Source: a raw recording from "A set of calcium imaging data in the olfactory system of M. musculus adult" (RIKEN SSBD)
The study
The authors use in vivo two-photon GCaMP imaging of sensory neurons, their axon terminals in glomeruli, and mitral/tufted cells, to compare activity during nasal airflow and during odors at several dilutions.

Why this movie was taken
It is one recording of a series, not chosen for what it shows. A living, tracheotomized adult mouse receives octylamine 1:100 (inferred from the label 'Oct100') for 12 s, under artificial sniffing, one cycle per 0.6 s (inferred). GCaMP3 reports calcium in mitral/tufted cells, probably dendrites in glomeruli (inferred). Odor onset, about 55 s, is inferred from signals in sampled trials, not recorded; the end would be about 67 s. Both panels show the same 509 x 24 µm strip, 0.66 µm per pixel. Top: fluorescence, fixed contrast, lightly smoothed. Bottom: dF/F against the mean of 48-53 s, 4 µm blur; black no change, red +30%, yellow +80%, white +150% or more, blue -25%, cyan -50%. 264 frames, 0.106 s apart, each the mean of 3 scans, cover 48.0-75.9 s of an 81 s recording. Motion and bleaching are not corrected and detector offset is not subtracted, so drift can mimic a signal change.

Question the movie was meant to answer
Does mitral/tufted cell calcium change around the odor period or with the sniff cycle, and if so where, when and in which direction?

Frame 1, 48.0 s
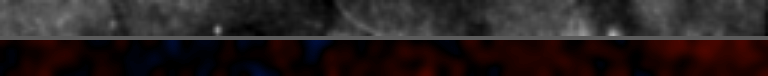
Mitral and tufted cells are the output neurons of the olfactory bulb. Each typically sends one apical dendrite into a single glomerulus, where its tuft receives glutamate from sensory axons that share one odorant receptor. Periglomerular and granule cells inhibit them, so an odor can raise their firing in some glomeruli and suppress it in others. Sensory neurons also respond to airflow pressure, so sniffing alone can drive rhythmic input. Here artificial sniffing sets that rhythm, and octylamine, an amine, should arrive near 55 s. GCaMP3 reports calcium entry that accompanies spiking and dendritic depolarization, though its slow decay will blunt a 0.6 s cycle.

The cells are now at their pre-odor baseline. Hazy patches of labelled neuropil, roughly 70-100 µm wide and split by dimmer gaps, are probably dendritic tufts in neighbouring glomeruli; a thin curved process at the edge of the middle patch may be a dendrite, and a few compact bright spots may be small somata or cut processes. Calcium sits close to the reference mean, slightly above it in the glomerulus-like area at the far right and slightly below in patches left of centre. One frame cannot separate sniff-locked or spontaneous activity from noise or drift.

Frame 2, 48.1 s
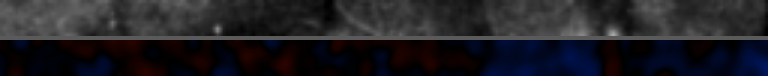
The mitral and tufted cells are still in their pre-odor state, and nothing here needs an odor to explain it. In the two glomerulus-like patches at the right, the GCaMP3 signal goes from about 4-6% above the reference mean to 2-4% below it within 0.1 s, while the other patches stay within their noise of a percent or so. The slight elevation noted at the far right was therefore momentary, not a standing difference between glomeruli.

The right-hand dip respects a fairly sharp border with the middle patch, which fits tufts in separate glomeruli following different input, perhaps sniff-driven. GCaMP3 takes several hundred milliseconds to decay, but a drop of several percent in 0.1 s is possible if these tufts hold a tonic signal well above their resting floor, because only part of that larger signal has to clear. The curved dendrite-like process and its surroundings stay in place to within a fraction of a micrometre, so movement is the less likely cause. Only recurrence every 0.6 s would support sniff-locked activity.

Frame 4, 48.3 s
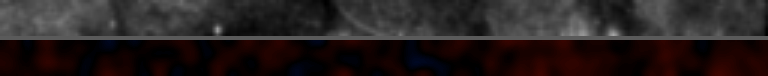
The mitral and tufted cells are still at pre-odor baseline, and the low GCaMP3 signal in the two right-hand glomerulus-like patches proves brief. It deepens to about 6-7% below the reference mean at 48.2 s, spreading evenly through the far-right patch, then both patches rise together to about 3-4% above it within the next 0.1 s. The other patches change by only a percent or two, within their noise.

A fast rise is easy to credit to calcium, since GCaMP3 brightens faster than it decays, so shared sniff-driven input to these tufts is possible. The far-right patch has gone from high to low and back in about 0.3 s, and a trough of that width is what one cycle of a 0.6 s rhythm would leave. The rest of the strip shows no matching change, which argues against slight tissue movement with pulse or breathing. One trough cannot establish a rhythm, and no glomerulus yet shows a sustained change.

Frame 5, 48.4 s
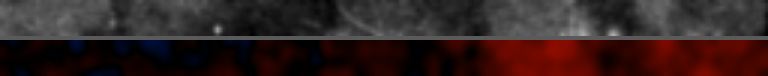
Mitral and tufted cells feeding the two right-hand glomerulus-like patches now show the first clear calcium rise, well before the inferred odor onset. GCaMP3 signal there climbs within 0.1 s from a few percent above the reference mean to roughly 14% in the inner patch and 10% in the far-right one. The dim gap between them rises much less, while the middle and left patches stay near baseline. This pattern fits dendritic tufts receiving a burst of input in particular glomeruli, probably from sensory neurons driven by airflow, though spontaneous bursting is possible. Tufts sharing one glomerulus would brighten together, as each patch does here.

The curved dendrite-like process does not move, and movement would not easily spare the other patches. The brief high at 48.0 s could have been the tail of a previous transient, with this rise starting the next. A repeat near 49.0 s would support sniff-locking.

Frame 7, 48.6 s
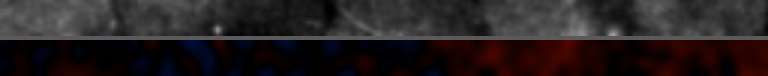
The mitral and tufted cell tufts in the two right-hand glomerulus-like patches have finished a short calcium transient. GCaMP3 signal holds at roughly 10-13% above the reference mean through 48.5 s, then falls to about 5% by 48.6 s in both patches together. The patches to the left stay mixed around baseline, so the transient remains confined to particular glomeruli. The input burst has probably ended, perhaps helped by periglomerular inhibition, which other work shows can curb both sensory terminals and tufts. Thin dendrites also clear calcium quickly.

The fall is quick for GCaMP3 but possible if the burst rides on a tonic signal, and the neighbouring patches show no movement or dimming to go with it. The slight elevation now resembles that at 48.0 s, one inferred sniff cycle earlier, and fits my suggestion that the first frame caught the tail of a previous transient. If sniffing drives these tufts, they should dip again at 48.7-48.8 s before rising near 49.0 s.

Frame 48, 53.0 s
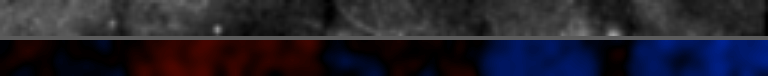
The mitral and tufted cell tufts in the two right-hand glomerulus-like patches are now at the low point of a repeating calcium rhythm, still before the inferred odor onset. The rhythm has run with little change since the start, with a period of 0.60 s and swings of about 7-8% either side of the mean in both patches, in step with each other. In the latest cycle GCaMP3 signal is low at 52.3 s, peaks near 52.7 s, strongest in the inner patch, then drops to about 8-9% below the mean by 53.0 s. The spacing matches the artificial sniff, so airflow-driven sensory input is the likeliest cause; in other work airflow drives sensory neurons in roughly half of glomeruli (PMC13116878). Because the reference averages over sniffs, a trough marks calcium clearing between bursts and need not mean inhibition.

Just left of centre, a patch and its dimmer neighbour rise about 5% at 53.0 s as the right side falls. They also carry a faint ripple of about 1%, roughly a third of a cycle out of step with the right side. Other work shows sniff-locked glomeruli can prefer different phases, but this single larger rise could as well be spontaneous.

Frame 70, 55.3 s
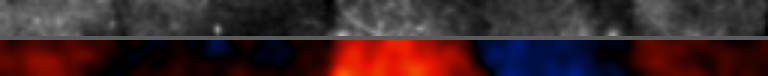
The mitral and tufted cell tufts in the middle glomerulus-like patch have just been strongly recruited, most likely by octylamine reaching sensory neurons that feed this glomerulus. GCaMP3 signal there is near the reference mean at 55.2 s and roughly 20-35% above it by 55.3 s, far beyond the earlier sniff-linked swings. The curved process stays in place while the surrounding neuropil brightens, so a calcium rise is likelier than movement. Its confinement to one patch fits tufts sharing a single receptor's input.

The far-left patch reaches about 10% in the same frame; its level of 4% at 55.1-55.2 s is no more than its pre-odor fluctuations, so it cannot be said to lead. The two right-hand patches, which had moved together, now separate: both dip at 54.8 s and recover by 55.1 s, and the rhythm would put both in a trough at 55.3 s, but only the inner one is low, while the far-right one is 6-12% up. That is probably the start of odor drive there. The inner dip is no deeper than pre-odor troughs, so it is not evidence of odor-evoked inhibition.

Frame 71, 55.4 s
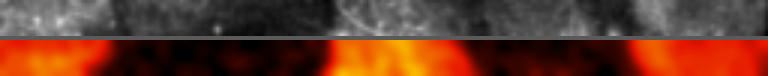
Octylamine now appears to be driving mitral and tufted cells in three separate glomeruli, all within about one inferred sniff. In 0.1 s, GCaMP3 signal rises from roughly 10% to 40% above the reference mean in the far-left patch, from 30% to 50-60% in the middle one, and from about 6-12% to 35-45% in the far-right one. The departure of the far-right tufts from their rhythm was therefore the start of a substantial response. The slightly later rise outside the middle patch may reflect sensory neurons that need more odor to fire, or slower buildup of excitation among cells of those glomeruli.

The inner right patch only returns from its dip to about baseline, as in earlier sniff cycles, so this frame cannot show whether its tufts are untuned to octylamine or simply slower. The patches left of centre stay near baseline. Sharp response borders and unmoved fine structure argue against drift or movement as the cause.

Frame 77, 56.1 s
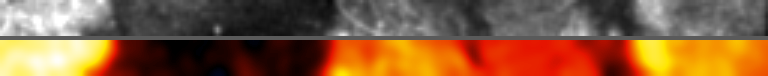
Octylamine now drives mitral and tufted cells in four glomerulus-like patches, with the sniff rhythm riding on the odor response. The inner right patch jumps from near baseline to about 30% above the reference mean by 55.5 s and 45% by 55.6-55.7 s, roughly triple its earlier airflow peaks. Its odor response begins at the phase where its airflow burst was due, one or two tenths of a second behind the middle patch.

GCaMP3 signal in the middle patch falls to about 25% at 55.8 s, then regains 55% by 56.1 s, about one sniff after its last peak. The two right-hand patches peak at 55.6-55.7 s and dip near 55.9 s, so they lag the middle by about 0.1-0.2 s. Differences in sensory input timing or local inhibition could produce this lag. The far-left tufts instead climb to about 120% with no clear trough, probably because sustained firing or slow GCaMP3 decay fills the gaps between sniffs. Patches left of centre rise by only about 5%, without suppression; this may be light from responding tissue out of focus.

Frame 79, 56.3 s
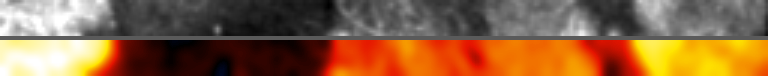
The mitral and tufted cells have entered another odor-driven sniff cycle, and the lag between glomeruli repeats. GCaMP3 signal in the inner right tufts climbs from about 30% to 50% above the reference mean, while the middle tufts fall from 55-60% to about 45%. The inner right patch now reaches roughly its level of 55.6-55.7 s about one inferred sniff later, so its lag behind the middle patch looks like a consistent phase difference. Opposite changes in adjacent patches are hard to explain by drift. Sensory neurons reached or excited at different times, or local inhibition, could set the phase.

The far-right tufts rise from about 60% to 75% across most of their patch, catching up with an edge that was already high, perhaps because different cells' tufts dominate there. The far-left tufts inch higher without a trough, consistent with calcium building up across sniffs. The patches left of centre stay near baseline.

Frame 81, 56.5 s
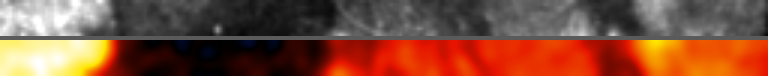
The mitral and tufted cell tufts are now between odor-driven bursts, and calcium falls across three responding glomeruli at once. From 56.3 to 56.5 s, GCaMP3 signal drops from about 45% to 25-30% above the reference mean in the middle patch, from 50% to just over 30% in the inner right, and from 75% to about 50% in the far-right. The middle tufts were already falling while the right-hand ones were still rising, so the lag shows in when each peak ends, and the falling phases then overlap. Input from sensory neurons has probably paused between sniffs, perhaps with help from local inhibition, and residual calcium or continued firing keeps the tufts above baseline.

The far-right patch's inner edge stays higher, near 70%, again suggesting unequal drive within it. The far-left tufts dim only slightly from their high plateau, a possible weak trough. Left of centre, dips of a few percent are too small and patchy to establish inhibition.

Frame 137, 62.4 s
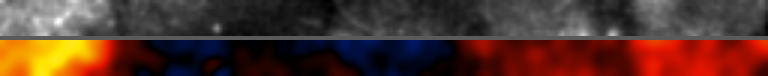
The mitral and tufted cells are adapting to octylamine at very different rates in different glomeruli, although the inferred odor period still has several seconds to run. Averaged over sniffs, GCaMP3 signal in the middle tufts, among the first to respond, falls from about 40% above the reference mean at 56.5 s to 12% by 58.5 s and is lost by about 60 s; it now sits 0-3% below the mean. The far-left tufts have dropped only from about 125% to 55-70%, and slow GCaMP3 decay could not hold them there for six seconds, so they are still driven. Their calcium now rises and falls by about 15 points with each sniff, in step with the right-hand patches: as the plateau subsides, the rhythm that was barely visible at the peak is plain.

Both right-hand patches keep their sniff rhythm, low at 62.0 s and peaking near 62.2 s, on a reduced odor elevation that is larger in the far-right. Airflow or odor delivery has therefore not simply failed. Desensitizing sensory neurons or growing local inhibition could silence one glomerulus selectively. The middle patch's slight deficit is not shared by its neighbours left of centre, so bleaching alone does not explain it; weak inhibition is possible, though the tissue has also shifted by about 1 µm.

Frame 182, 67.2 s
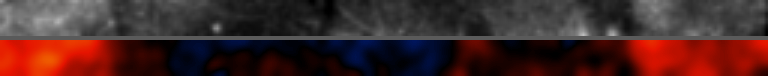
Mitral and tufted cells have kept adapting to octylamine up to about the inferred odor end, and only two glomeruli still hold a clear odor elevation. GCaMP3 signal in the far-left tufts has halved, from roughly 55-70% to about 30% above the reference mean, and still ripples by about 5% either side with each sniff. It was already low at 66.6 s, so odor removal at 67 s is unlikely to explain the decline. Desensitizing sensory neurons or growing inhibition probably weakens their drive slowly; in other work, habituation of glomerular responses to prolonged odor mostly reflected reduced sensory input (PMC4585128).

The inner right tufts are back to about their pre-odor rhythm, from slightly below the mean at 66.8 s to roughly 8% above at 67.1 s. Far-right tufts swing in step, from about 8% to 30%, so their cycle rides on a persistent elevation. Airflow drive therefore outlasts most of the odor response. The middle tufts remain 2-3% low, no deeper than at 62.4 s, while the patches left of centre stay at the mean. That weakens steady bleaching as its cause and leaves weak inhibition or a small tissue shift.

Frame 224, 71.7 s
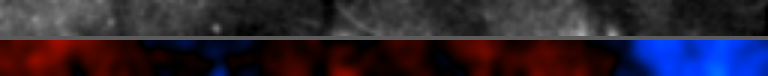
The mitral and tufted cells have moved into a post-odor state, and the change came abruptly about 12 s after the odor response began. The far-right tufts make a last sniff peak of about 30% at 67.0-67.1 s, then skip the next one: GCaMP3 signal crosses the reference mean at 67.5 s, with a time constant near 0.4 s, and settles about 22% below it with no sniff rhythm left. The drop implies that these cells had calcium-generating activity before odor. Losing the airflow bursts alone would lower their mean, since calcium normally never clears fully between sniffs. Desensitized sensory neurons, lingering periglomerular inhibition or afterhyperpolarization could silence them.

Airflow has not stopped, because the inner right tufts keep a weaker sniff rhythm after 68 s. Their mean climbs from slightly below baseline to about 10% up by 71 s. The middle tufts swing from 2-3% below baseline to about 4% above within about two seconds, which suggests release from weak odor-evoked inhibition. Far-left tufts fall from about 30% to 14% by 68.2 s, then more slowly to about 10%. Neighbouring patches hold their position and do not dim comparably, and repeats of this odor in the same field show the same far-right drop, so a focus shift is an unlikely cause.

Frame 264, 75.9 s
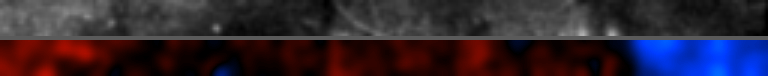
Suppression of the far-right mitral and tufted cell tufts has lasted, making it the most durable after-effect here. Their GCaMP3 signal stays about 22% below the reference mean, nearly 9 s after the inferred odor end, with no detectable sniff rhythm and no recovery since 71.7 s. Such a long deficit fits lost sensory drive or lasting inhibition better than a brief afterhyperpolarization. The tissue holds its position and other patches do not dim with it, so a focus shift is unlikely.

The inner right tufts still follow the sniff weakly, at about a quarter of their pre-odor swing, with troughs and peaks at 75.3 and 75.7 s, while their mean slides from about 10% to 4-5%. Airflow therefore still reaches the nose, and the far-right silence belongs to that glomerulus. The middle tufts stay about 5-6% up. The far-left tufts dip to about 7% near 73 s, then return to about 14%. Most of that extra brightness runs along a thin process that climbs from about 10% to 22% after 73.5 s, while the small bright spots beside it stay put. One or a few dendrites have probably become active again; a simple GCaMP3 decay tail would have continued to fall.

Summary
Mitral and tufted cells collect receptor-specific input in glomeruli and pass it on after local inhibition has shaped it. Before odor, tufts in two right-hand glomerulus-like patches followed a 0.60 s rhythm, in step and about 7-8% either side of the mean, probably driven by airflow. At 55.3-55.5 s, octylamine probably recruited four patches within about 0.2 s: the middle first, with far-left and far-right starting in the same frame or the next, then inner right. Sniff-linked swings continued on top, with the right-hand peaks lagging the middle by about 0.1-0.2 s.

The responses then diverged. The middle patch lost its elevation by about 60 s. Far-left tufts peaked at about 130% near 56-57 s and declined through the odor to about 30%, rippling with each sniff. Near 67.3 s the odor response ended: far-left stepped down, while the far-right lost its rhythm and fell within about a second to 22% below baseline, where it remained at 75.9 s. The middle patch moved from slightly below to slightly above baseline, and inner right climbed over about 4 s. Slow adaptation thus came first, and loss of odor input probably ended the response.

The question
Largely answered. Calcium clearly rises near the inferred odor onset in four glomerulus-like patches (55.3-56.3 s), while patches left of centre change by 5-7% at most. It clearly falls below baseline only afterward, in the far-right patch (67.5-75.9 s). A small deficit of 2-3% in the middle patch late in the odor (62.5-66.9 s) reverses when the odor ends.

Sniff-linked modulation is clear in both right-hand patches before odor and throughout it, in the middle patch until about 60 s, and in the far-left patch from about 57 s to the odor end. Afterward it persists weakly in inner right and vanishes in far-right. Three repeats of the same odor in this field show the same onset pattern, lag and far-right suppression. Without recorded sniff or valve times, or a clean-air control, the cause remains inferred.

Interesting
1. The far-right tufts go from persistent excitation to lasting silence, losing even their airflow rhythm, while inner right keeps some. This could reflect sensory neurons desensitized by the odor that no longer answer airflow, or prolonged inhibition confined to one glomerulus. I am confident of the dimming, because repeats reproduce it and neighbours do not dim with it, but less so of its cause. Imaging the sensory terminals and blocking GABA receptors would separate the two.

2. Adaptation differs strongly between glomeruli, complete by about 60 s in the middle and still incomplete at 67 s in far-left and far-right. In other work, habituation to prolonged odor mostly reflected reduced sensory input (PMC4585128), but the middle patch's rise at odor end suggests some inhibition too. I am confident of the difference between glomeruli. The uneven fading along the far-left kymograph line is weaker evidence, since its faster-fading end lies toward the patch edge. Simultaneous imaging of sensory axons could locate the adaptation.

3. Inner right rises slowly for about 4 s after the odor in this trial and in the repeats, which may be rebound or release from inhibition. A thin far-left process also brightens after 73.5 s, but only in this trial, so it is probably spontaneous. My confidence in the first is moderate and in the second low; recording airflow and adding clean-air and no-airflow trials would test both.

